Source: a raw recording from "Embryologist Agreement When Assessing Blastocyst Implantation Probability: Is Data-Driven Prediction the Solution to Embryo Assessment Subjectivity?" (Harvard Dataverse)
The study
143 time-lapse recordings, each of one human IVF embryo in a microwell. The deposit's spreadsheets show that embryologists and a model graded the videos for implantation probability and that three embryologists gave Gardner scores. There are no treatment or control groups.

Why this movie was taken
It is one of the recordings collected for grading, not chosen for a particular event. One living embryo lies in a round well of a time-lapse incubator (EmbryoScope-type, inferred); the large ring is the well wall. Grey is label-free transmitted light at one focal plane, so out-of-focus parts are poorly seen. 467 frames, about 15 min apart (slightly uneven), run from 0.3 to 116.9 h on the instrument's clock; zero is not stated (inferred: insemination). Frame 100 = 25.0 h, 200 = 50.1 h, 300 = 75.1 h, 400 = 100.1 h. Pixel size, insemination method and culture conditions are unknown; no stimulus is recorded. The compressed video was shrunk to 360 px, corner labels blanked, contrast fixed, no registration; abrupt whole-field changes are probably from the instrument or dish handling. This embryo's grades and outcome are not given.

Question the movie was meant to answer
How does this embryo's appearance change over the recording, when, and what could a grader judge from it?

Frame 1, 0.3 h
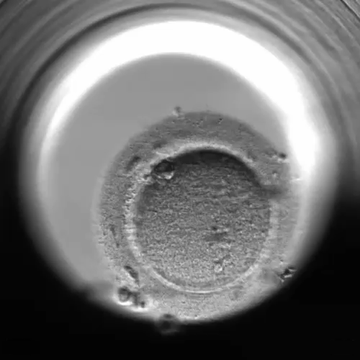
A single human egg at the one-cell stage, probably just inseminated, is starting development. Its large, finely granular cytoplasm holds the mitochondria, maternal mRNA and proteins that normally drive the first divisions, before the embryo's own genome takes over at around the four- to eight-cell stage. The thick zona pellucida surrounds it as a broad glycoprotein coat, with a few dark clumps on its outer face that are probably leftover cumulus cells. A small rounded body between egg and zona is most likely the first polar body, which would mean the egg had reached metaphase II.

No pronuclei or cleavage furrow are visible. That fits the inferred clock: sperm entry normally triggers calcium oscillations, second polar body release and, hours later, two pronuclei. Fertilization is therefore not yet shown. If the clock does start at insemination, an egg already stripped of its cumulus would fit ICSI, but the method is not recorded. The blurred dark streak across the zona on one side is more likely out-of-focus cumulus residue than a needle track. The small refractile cluster in the cytoplasm could be an inclusion or granular material.

Nothing is being perturbed. The recording follows whether and when this cell forms pronuclei, cleaves, compacts and builds a blastocyst, with the timing, symmetry, fragmentation and final structure that graders use.

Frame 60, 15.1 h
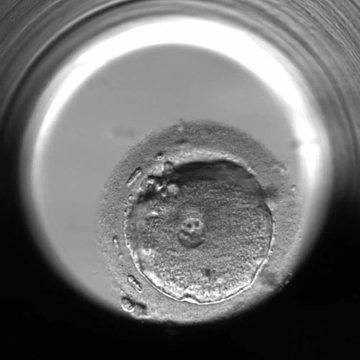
The egg has been fertilized and is now a zygote with what look like two pronuclei, one parental genome in each. They are faint at 7.8 h, lie side by side near the cell centre at 10.1 h, and by 15.1 h are pressed together and partly overlapping. The dark spots inside are nucleolar precursor bodies, clearest in the upper pronucleus. In other zygotes, a sperm-derived microtubule aster and dynein bring the pronuclei together, and DNA replication occurs at this stage; neither is visible here.

From about 10 h, granular cytoplasm withdraws from parts of the cortex, leaving a smoother rim. This cortical halo probably reflects mitochondria and other organelles moving inward on microtubules. The cell surface also becomes shallowly dented, perhaps through cortical actomyosin remodelling.

The body beside the egg already reads as several small pieces by about 1 h, though focus also settles then. At 2.3 to 2.6 h a larger lumpy cluster rises from the surface as the egg draws away from the zona there. That timing fits second polar body release beside a fragmented first one, though the bodies cannot be assigned. A grader could score probable normal (2PN) fertilization; the pronuclear envelopes remain intact and cleavage has not begun.

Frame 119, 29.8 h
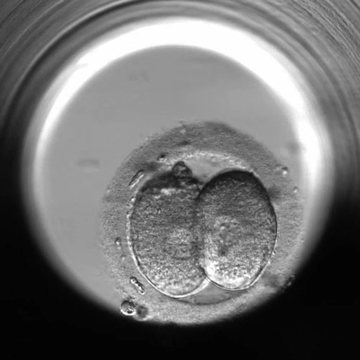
The zygote has completed its first mitosis and is now a two-cell embryo. Up to 22.1 h the pronuclei stay pressed together, with nucleolar precursor bodies gathering near their interface. In other human zygotes, chromatin clusters there too, which helps the spindle capture both genomes.

Between 22.1 and 22.3 h the pronuclear outlines disappear, leaving a faint pale patch that is gone by 22.6 h; this indicates envelope breakdown as CDK1 activity rises. By then the cell is rounder, its surface dents are gone and granular cytoplasm has refilled the clear cortex, probably through mitotic changes in cortical tension and microtubules. The spindle itself cannot be seen.

The cell is still undivided at 24.8 h but fully split at 25.0 h, presumably by an actomyosin ring, about 2.7 h after the pronuclei fade. A paler, rounded area in each blastomere, clearer by 29.8 h, is probably a re-formed nucleus. The dark inclusion went to only one daughter. A grader could record pronuclear fading, division timing, nearly equal blastomeres and little new fragmentation, though the polar-body cluster hides part of one cell.

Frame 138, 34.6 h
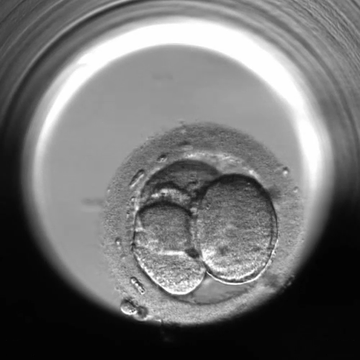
Both blastomeres have entered their second mitosis, but only one has divided so far. The right nucleus, confirmed by a ring of nucleolar precursor bodies at 30.6 h, and the paler left one both persist to 32.6 h. The left one is gone at 32.8 h and the right one at 33.1 h, leaving evenly granular cytoplasm, as expected when CDK1 activity breaks down nuclear envelopes and spindles assemble. The lag of only about 15 minutes suggests both daughters kept similar cell-cycle timing.

Between 34.3 and 34.6 h, the left blastomere, the first to lose its nucleus, cleaves abruptly while the right stays whole, still without a clear nucleus. The left cell's territory now shows three compartments: a crescent under the zona, a middle block and a lower lobe. This could be division into three cells, perhaps from a multipolar spindle, which in other embryos often missegregates chromosomes. Overlapping daughters, a deformed furrow or a large fragment could look similar in one focal plane. A grader should note asynchronous, possibly irregular cleavage and check whether three nuclei form.

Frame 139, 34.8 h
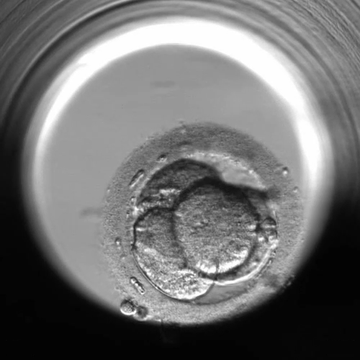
The right blastomere has now cleaved too, within about 15 minutes, so the embryo probably has four cells. A rounded daughter bulges over the centre of the embryo, and the crescent behind its outer edge is probably its sister. The overlap suggests a spindle tilted toward the optical axis. In other embryos, such crossed division planes give a compact tetrahedral packing.

The sharp line across the left blastomere's territory has softened into a diagonal shading change. The middle block and lower lobe now read as one cell below the upper crescent, which weakens my suggestion of a three-way division. A transient furrow, a cortical fold or overlapping cells explains it better, though a hidden boundary remains possible and nuclei have not re-formed to settle the count.

Small bodies now lie at the right edge, either displaced polar-body material or new fragments. A grader could record near-synchronous second divisions, a favourable sign, with cell number and symmetry provisional.

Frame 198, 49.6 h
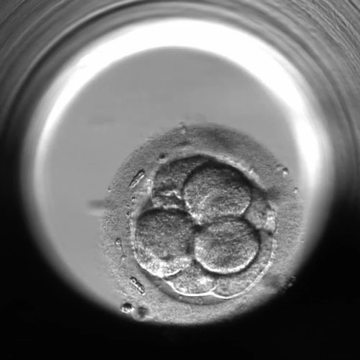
The embryo spends about twelve hours as a quiet four-cell stage, then completes most of its third round of cleavage in about an hour and a half. From 35 to about 45 h the blastomeres barely move, consistent with a long interphase of DNA replication and growing reliance on the embryo's own genome, as known from other human embryos; nuclei are not clearly resolved here.

The large central blastomere elongates by 46.8 h and is two rounded cells at 47.1 h. The outer crescents on both sides then change outline and probably divide, leaving a small pale compartment at the right. Between 48.3 and 48.6 h the lower left blastomere divides, giving a rounder cell above a smaller profile at the lower edge. Six cells are clear by 49.6 h and eight are probable, with some hidden; the pale compartment could still be a fragment. Smaller cells without overall growth are expected of cleavage.

The line across the lower left cell returns by about 35.3 h and lasts until that cell divides near 48.5 h. It is probably an overlapping neighbour's edge, further weakening the three-way division idea. A grader could record closely spaced third divisions and limited fragmentation, with no compaction yet.

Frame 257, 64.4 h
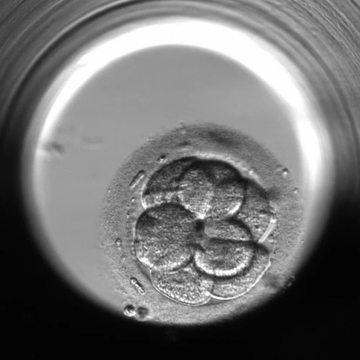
The embryo has settled into a roughly eight-cell stage, with little further cleavage for these 15 hours. The third round of divisions is already over as the interval starts: the small profile at the lower edge fills out into a full blastomere against the zona by about 50.5 h, and the cells then largely hold their places. This pause fits the long cell cycle seen in other human embryos during major genome activation, though transcription is not visible here.

The pale compartment on the right gradually broadens and is granular, so it is more likely a blastomere than a fragment. A line crosses the lower right cell from the start and later extends beyond its outline, suggesting an overlapping neighbour rather than a furrow.

At 64.4 h the upper central cell looks two-lobed with a notch, possibly starting the fourth round. Fainter lobing at 52.1 to 54.6 h faded, so overlap remains possible. Distinct cell borders show no compaction. A grader could record about seven to nine cells with low fragmentation.

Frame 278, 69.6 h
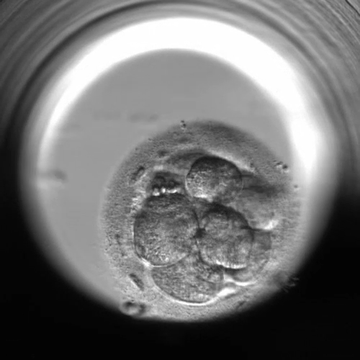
The embryo leaves its quiet eight-cell stage and becomes restless, probably entering the fourth round of cleavage. Between 66.9 and 68.9 h the cells on the right round up and draw inward, opening gaps beneath the zona. Mitotic rounding by cortical actomyosin would explain this; early contractility before compaction is an alternative. By 69.6 h the upper cell is distinctly smaller, consistent with division and a hidden sister, but no furrow is caught. A dark cap on the left cell at 68.9 h is largely gone by 69.6 h, so it was probably an overlapping neighbour or surface deformation.

The upper cell's notch smoothed out by 66.1 h, so it was not the start of division, as I had suggested. Small refractile bodies become clearer at upper left, perhaps fragments or polar-body remnants, although focus also shifts. Borders remain distinct: a grader could record about eight or more cells, modest possible fragmentation and no established compaction.

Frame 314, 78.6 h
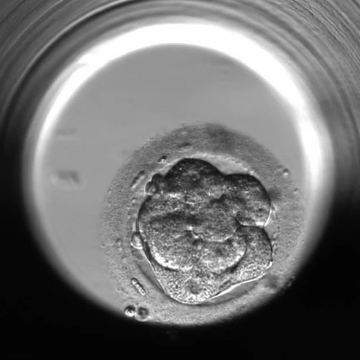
The embryo completes much of its fourth round of cleavage, then starts compacting into a morula. By 71.1 h the large left blastomere has given way to smaller cells and a line bisects its central neighbour. By 74.1 h many small, distinct cells are present, perhaps 12 to 16, though a focus shift also reveals some. These divisions favour mitotic rounding as the cause of the earlier restlessness.

From about 77 h, the cells flatten against one another, fastest between 77.1 and 78.6 h. Internal borders blur, and the left and lower cells now share a smooth outer edge. In other human embryos, rising cortical actomyosin tension drives this, while E-cadherin adhesion helps hold the contacts; polarity and junctions cannot be seen here.

Compaction is incomplete: two right-hand cells still bulge around a deep cleft. Small bodies outside the mass on the left are probably excluded fragments or polar-body remnants. A grader could record compaction onset near 77 h, mostly inclusive, with no blastocoel.

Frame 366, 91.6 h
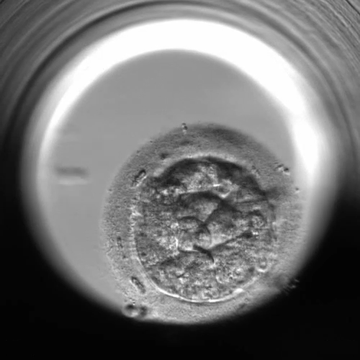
The morula finishes compacting after a partial setback, then probably begins making its blastocoel. By 80.9 h the cells pull into one mass and the right cleft nearly closes, but from about 81.4 h several cells round out again, around deep clefts by 82.4 h. Mitotic rounding, which temporarily loosens contacts, explains at least part of this: the large upper right cell elongates at 83.1 h and is two smaller cells at 83.4 h, and the upper left lobe is also replaced by smaller ones. A brief failure of compaction may add to it. The right side closes by 85.1 h while the left is still lobed, and the mass is smooth with blurred borders by 87.4 h. The small bodies stay outside it, supporting exclusion of fragments or polar-body remnants.

Between 89.4 and 91.6 h the embryo swells to nearly fill the zona, and smooth, clear areas bounded by sharp lines appear inside. In other embryos, outer cells seal with tight junctions and pump sodium inward, drawing water into small spaces that merge. Focus also shifts, so some lines may be cell borders. A grader could record full compaction near 87 h and probable early cavitation; inner cell mass and trophectoderm cannot yet be graded.

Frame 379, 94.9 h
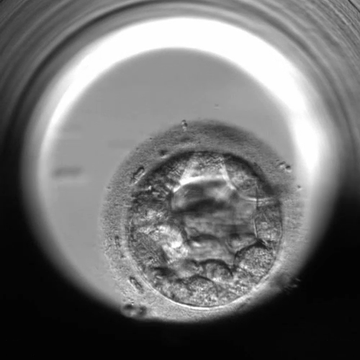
The embryo becomes an early blastocyst as its scattered fluid spaces give way to one main blastocoel, which confirms the cavitation I called probable. Until 92.6 h, several clear areas are separated by cell borders. From 93.4 h, the space under the upper cells deepens, and by 94.4 to 94.9 h it joins a broad, smooth region across the centre. In mouse embryos, fluid driven by sodium pumping opens cell contacts, and small pockets then drain into larger ones. Similar merging is likely here, though pressure and ion transport are not visible.

The expanding fluid pushes cells outward: the embryo's outline rounds up and presses more closely against the zona, while a boxy cell on the right narrows against the wall, as future trophectoderm would. Lower cells still bulge into the cavity. A thicker left or lower group could become the inner cell mass, but this is a guess. A grader could record blastulation, roughly Gardner expansion 1 to 2; inner cell mass and trophectoderm grades remain premature.

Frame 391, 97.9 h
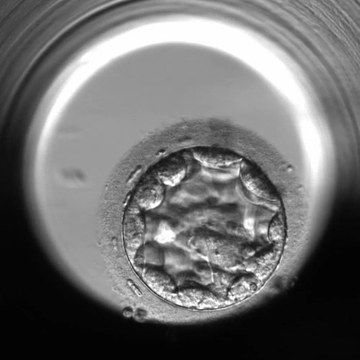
The blastocoel turns the embryo from an early blastocyst into a largely hollow one, with trophectoderm now recognisable as a wall of separate cells. Between 95.4 and 96.4 h the upper cells thin into lens shapes against the zona. By 97.4 to 97.9 h the thick left side has also opened into a single row of bulging cells, which weakens my guess that it was the future inner cell mass.

The embryo's diameter ends roughly 5% larger and the zona narrows slightly, so the wall is holding fluid under pressure. Growth is not smooth: the outline slips back by about 2% around 96 to 97 h, then expands quickly. A brief leak through a young seal would explain the dip. In other embryos, Na⁺/K⁺-ATPase pumping and tight junctions drive the filling, while the wall cells stretch. A sharper focus near the equator exaggerates the clarity.

A granular patch toward the lower right of the cavity could be the inner cell mass or out-of-focus trophectoderm. Fine lines across it at 97.9 h are probably cell borders or cytoplasmic strands. A grader could record Gardner expansion about 2 to 3, with few, large trophectoderm cells in this plane.

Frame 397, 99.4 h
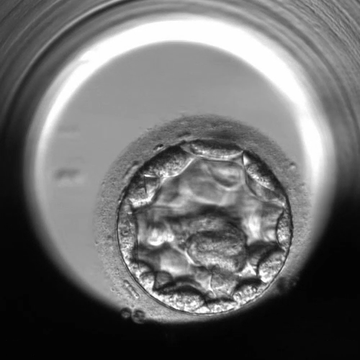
The blastocoel keeps filling, and a candidate inner cell mass now stands out. The granular patch on the lower right of the cavity gains a curved edge from about 98.6 h, and by 99.1 to 99.4 h it is a rounded, sharply bounded body, clear of the wall cells to its right. This strengthens the inner cell mass reading: its cells probably pull together through adhesion and cortical tension as fluid frees them from the wall. A focus shift, or a large trophectoderm cell seen face-on, could still look similar.

The embryo widens by about 7%, roughly a quarter more volume if spherical, and the zona thins. Upper left, a bulging wall cell flattens into a long wedge, as expected when trophectoderm stretches under fluid pressure. New lines in its neighbour and in the lower wall from 98.1 h could be divisions, but overlapping borders are possible.

A grader could record Gardner expansion about 3 and provisionally assess a compact inner cell mass.

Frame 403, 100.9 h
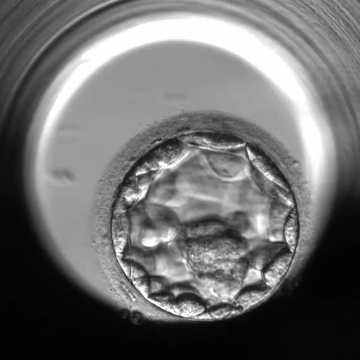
The blastocoel keeps filling at a fairly steady pace, and the embryo is now stretching its coat. Its diameter grows by about 7 to 8%, roughly a quarter more volume if spherical, while the zona thins by nearly a fifth. Continued ion and water transport into a sealed cavity would explain this. The upper trophectoderm cells lengthen and thin as the wall stretches, but several lower cells still bulge inward, so they have flattened less.

The candidate inner cell mass changes its outline: the sharp oval fades from 99.6 h, and by 100.9 h it is part of a taller granular mass reaching toward the lower wall. My earlier reading of a separate rounded body was too narrow; the oval was probably one part of a larger cell group. Cells packing together could blur those borders, as could focus or a rising wall.

A grader could record Gardner expansion 3, approaching 4, with a probable inner cell mass whose compactness is uncertain.

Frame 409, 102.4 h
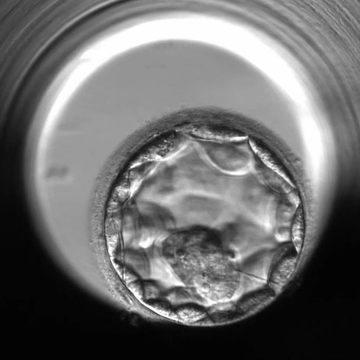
The blastocyst keeps expanding while its probable inner cell mass gathers into a clearer, tapered body. Continued fluid entry widens the embryo by about 6 to 7%, roughly a fifth more volume if spherical, and the zona thins again. The upper trophectoderm cells flatten further, while several lower ones still bulge inward.

The upper band and lower granular region become less separate, and from 101.6 h they look like one mass leaning to the left. This supports the larger cell group I proposed; adhesion and cortical tension probably pack the cells, though focus also shifts. A fine thread, short at 101.1 to 101.4 h, spans the gap to the right wall by 102.4 h. It is probably a cytoplasmic string, perhaps a retained contact drawn out as the wall moves away, but a trophectoderm border is possible. A small round body in the mass from 101.1 h could be a vacuole or cell debris.

A grader could record expansion 3 to 4 and a more convincing inner cell mass.

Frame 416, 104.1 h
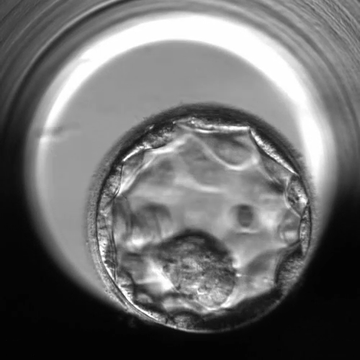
The inner cell mass rounds up into a compact dome while the blastocoel keeps filling. Its ragged upper right edge is smooth by 103.4 h, most of the change coming after 102.9 h, and the dome then holds its shape. Adhesion and cortical tension probably minimise its exposed surface. This strengthens the inner cell mass reading, though focus may sharpen the edge. The embryo widens by about 7%, roughly a fifth more volume if spherical, and the zona thins again.

The thread to the right wall persists to 103.9 h but is mostly lost at 104.1 h, leaving a small bead at the inner cell mass edge. A stretched cytoplasmic string may have snapped, or left focus.

Beside the dome, a diffuse dark patch becomes a discrete rounded body by 102.9 h. It could be a trophectoderm cell rounding for mitosis or a shed cell. An upper right wall cell also bulges from 103.6 h, perhaps mitotic rounding; no division is seen.

A grader could record expansion approaching 4 with a compact inner cell mass.

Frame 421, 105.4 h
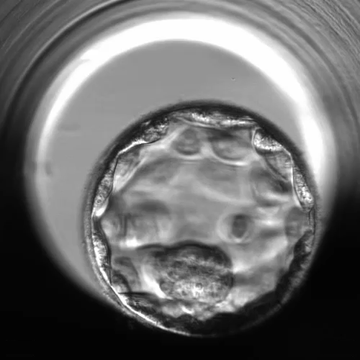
The trophectoderm is adding cells as its wall stretches. A lower right wall cell, still one smooth bulge at 104.4 h, appears as two rounded lobes split by a deep notch at 104.6 h; these flatten along the wall by 105.4 h. This is probably a mitosis, with the daughters respreading under fluid pressure. A second rounded profile appears beside the upper wall cell at 104.6 h and persists, perhaps another division, though out of focus. The bulging upper right cell simply elongates, so my mitotic rounding suggestion there is unsupported.

The embryo widens by only about 4%. The inner cell mass lowers and broadens into a flatter cap, perhaps spreading as its underlying wall stretches; tilt or focus could contribute.

The rounded body beside it has lasted over two hours without dividing and now shows a dark core inside a pale outline. This weakens the mitosis reading and leaves a shed cell or protruding wall cell. Expansion still approaches Gardner 4.

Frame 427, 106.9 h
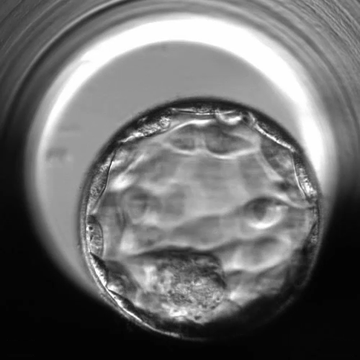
The blastocyst keeps stretching, and its wall cells flatten as fluid pressure spreads them. The embryo widens by only about 3 to 4%, similar to the last interval, and the zona is thinner. The two rounded profiles inside the upper wall broaden into flat neighbours sharing one border, consistent with daughters respreading, although the division itself was not clearly seen.

The body beside the inner cell mass loses its isolated outline from 106.1 h. By 106.9 h it is a bulge continuous with long cell borders, so it is more likely a protruding trophectoderm cell than a shed one, perhaps bulging over its nucleus. A left wall cell becomes short and oval from 106.4 h, either after division or while rounding for it.

The inner cell mass briefly looks two-tiered, with a side notch at 106.4 to 106.6 h, then reads as one rougher-edged mass. Cell rearrangement or focus could explain this. A grader could still record a compact inner cell mass in a blastocyst near Gardner 4, with no hatching.

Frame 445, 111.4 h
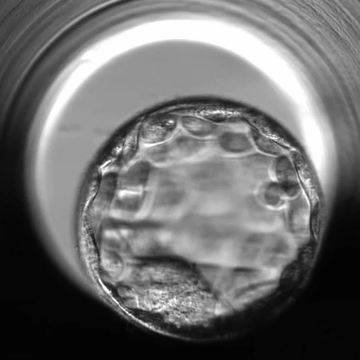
The blastocyst abruptly shrinks a little, then refills, so its fluid seal probably failed briefly. Between 107.1 and 107.9 h its diameter falls by about 3%, roughly 9% of its volume if spherical. It stays there until about 109 h and regains its former size only near 111 h, so the net gain over 4.5 h is under 1%. In other human blastocysts, contraction is attributed to fluid leaving through weak tight junctions (PMC6993166); wall cells contracting could also expel it, and neither is visible here. The loss is far below the 50% of volume that one study counts as collapse (PMC6993169).

The wall cells bulge as their tension falls. The upper left cell, flat at 106.9 h, is rounded by 107.6 h beside a pointed junction, and by 111.4 h much of the upper wall is scalloped. On the right, the protruding cell gains rounded neighbours from 107.4 h and ends as a three- or four-lobed cluster. Cells rounding for division might have opened the seal, but the two changes coincide, focus exposes more cells, and blebbing or fragmentation is not excluded.

The inner cell mass forms a dome at 107.6 to 108.4 h, perhaps as its underlying wall relaxes, then lowers into a sloping wedge. A grader could record a weak contraction with recovery near Gardner 4, without hatching.

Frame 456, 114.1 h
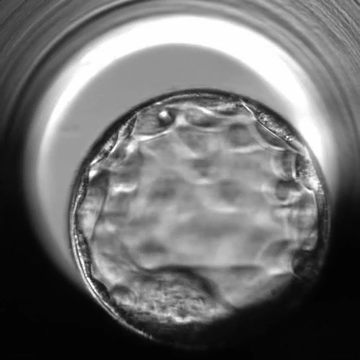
The blastocyst keeps refilling after its contraction: its diameter grows by about 6% in 2.7 h, roughly a fifth more volume if spherical, and the zona thins again. This carries on the rise of about 2% per hour that began near 109 h and takes the embryo well past its earlier size. The seal has therefore recovered, which argues against a lasting pump failure, a persistent leak or a zona stretched to its limit.

The trophectoderm spreads under this load. The upper left cell flattens, and by 114.1 h the lobed right cluster is less distinct and lies closer to the wall, favouring living cells over fragments. Dark patches framed by pale curved borders now cover the cavity, probably trophectoderm cells seen face-on, though focus shifts too. A refractile sphere becomes distinct in the upper left cell from 111.9 h and persists, perhaps a lipid droplet, vacuole or engulfed debris.

The inner cell mass rounds into a steep dome around 112.9 h, then lowers into a broad cap by 114.1 h, so its shape still fluctuates. A grader could record Gardner 4, a cohesive inner cell mass and many-celled trophectoderm, without hatching.

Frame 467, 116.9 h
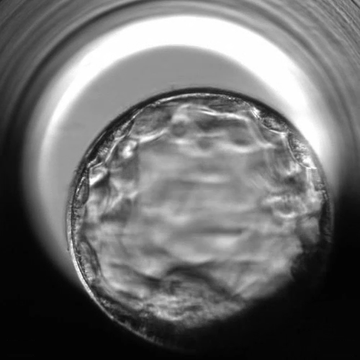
The blastocyst expands further, then draws in slightly in the last frame. Its diameter rises by about 3% to 116.6 h, with a stall near 114.6 to 114.9 h when the left side steps inward. At 116.9 h the outline has pulled in by about 2% along the top and left within 15 minutes, and wall cells bulge. This is probably the start of another small contraction, but one frame cannot show how far it goes or whether it recovers. There is no large collapse or hatching.

The left trophectoderm reorganises. A broad, smooth-edged profile at 114.1 h is interrupted by a deep notch at 114.6 h, and two rounded lobes bulge into the cavity by 115.9 h. Division with incomplete respreading is plausible, but neighbours coming into focus could look similar. The refractile sphere in the upper left cell is lost between 114.6 and 115.1 h, moved or out of plane, so it was less persistent than I suggested.

The inner cell mass flattens by 115.4 to 115.9 h, then shows a narrow ridge at 116.9 h, just as the outline draws in. Wall relaxation, tilt or focus could explain this, so its final compactness is uncertain. A grader could record Gardner 4, many-celled but uneven trophectoderm, and a provisional inner cell mass grade.

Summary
The system is a human zygote that divides without overall growth, then builds a pumping epithelium around a small inner cell group. Two probable pronuclei are together by 10.1 h, lose their envelopes at 22.1 to 22.3 h, and the cell splits by 25.0 h. Second cleavages at 34.6 and 34.8 h give a probable four-cell embryo. After twelve quiet hours, third divisions run from 47.1 to about 48.6 h, followed by a pause that fits major genome activation (known from other embryos). A fourth round from about 69 h precedes compaction from about 77 h. The mass loosens from 81.4 h, with a division at 83.4 h, and is compact by 87.4 h. Scattered fluid spaces merge into one blastocoel by 94.9 h. Sealed, ion-pumping trophectoderm probably drives expansion: the diameter rises about 1.6-fold by 116.9 h, roughly four times the volume if spherical. Filling is interrupted by small contractions: about 2% of the diameter near 96.5 h, 3% at 107.1 to 107.9 h, and probably another in the last frame. The wall stretches, gains probable new cells, and the zona thins. A probable inner cell mass forms a compact dome at 104.1 h, then changes shape repeatedly. No large collapse or hatching is seen.

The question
The movie answers it clearly for timing and expansion, partly for quality. Frames at 10.1 to 25.0 h support 2PN scoring, pronuclear fading and first cleavage. Near-synchronous second divisions (34.6 to 34.8 h), closely spaced third divisions (47.1 to 48.6 h), limited fragmentation (49.6 h), compaction (77 to 87 h) and cavitation (94.9 h) show orderly progress, generally favourable to graders. A weak contraction with recovery (107.1 to 111 h) could also be noted; clearer collapse is linked to lower pregnancy rates in other embryos (PMC10546075). By 116.9 h a grader could record Gardner 4: large cavity, thin zona, unhatched. Trophectoderm looks many-celled but uneven. The inner cell mass is best judged at 104.1 h and is provisional at the end, because focus and tilt obscure it. Exact cell counts, chromosome content and implantation cannot be judged.

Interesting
1. The zona thins from broad (94.9 h) to a narrow line (116.9 h), apparently more than stretching at constant volume predicts. Embryo proteases or matrix compaction could contribute. Low confidence, since its outer edge is faint. Test: measure zona volume in 3D and compare inflation with protease inhibition in donated research embryos.

2. Compaction partly reverses from 81.4 h, then recovers by 87.4 h. At least one rounded cell divides at 83.1 to 83.4 h, so mitotic rounding probably loosens contacts, though contractility may also fail briefly. The reversal and that division are fairly certain, the causal link is not. Test: image live chromatin and membranes, and ask whether mitoses precede loosening in many embryos.

3. The blastocyst loses about 9% of its volume between 107.1 and 107.9 h as wall cells bulge, then refills at about 2% of its diameter per hour from 109 h. Dividing trophectoderm cells might break the seal; in mouse blastocysts, mitosis can do so. Alternatively, fluid loss itself slackens the wall and lets cells bulge. High confidence in the contraction, low in its cause. Test: correlate volume, labelled divisions and dextran tracer leakage.

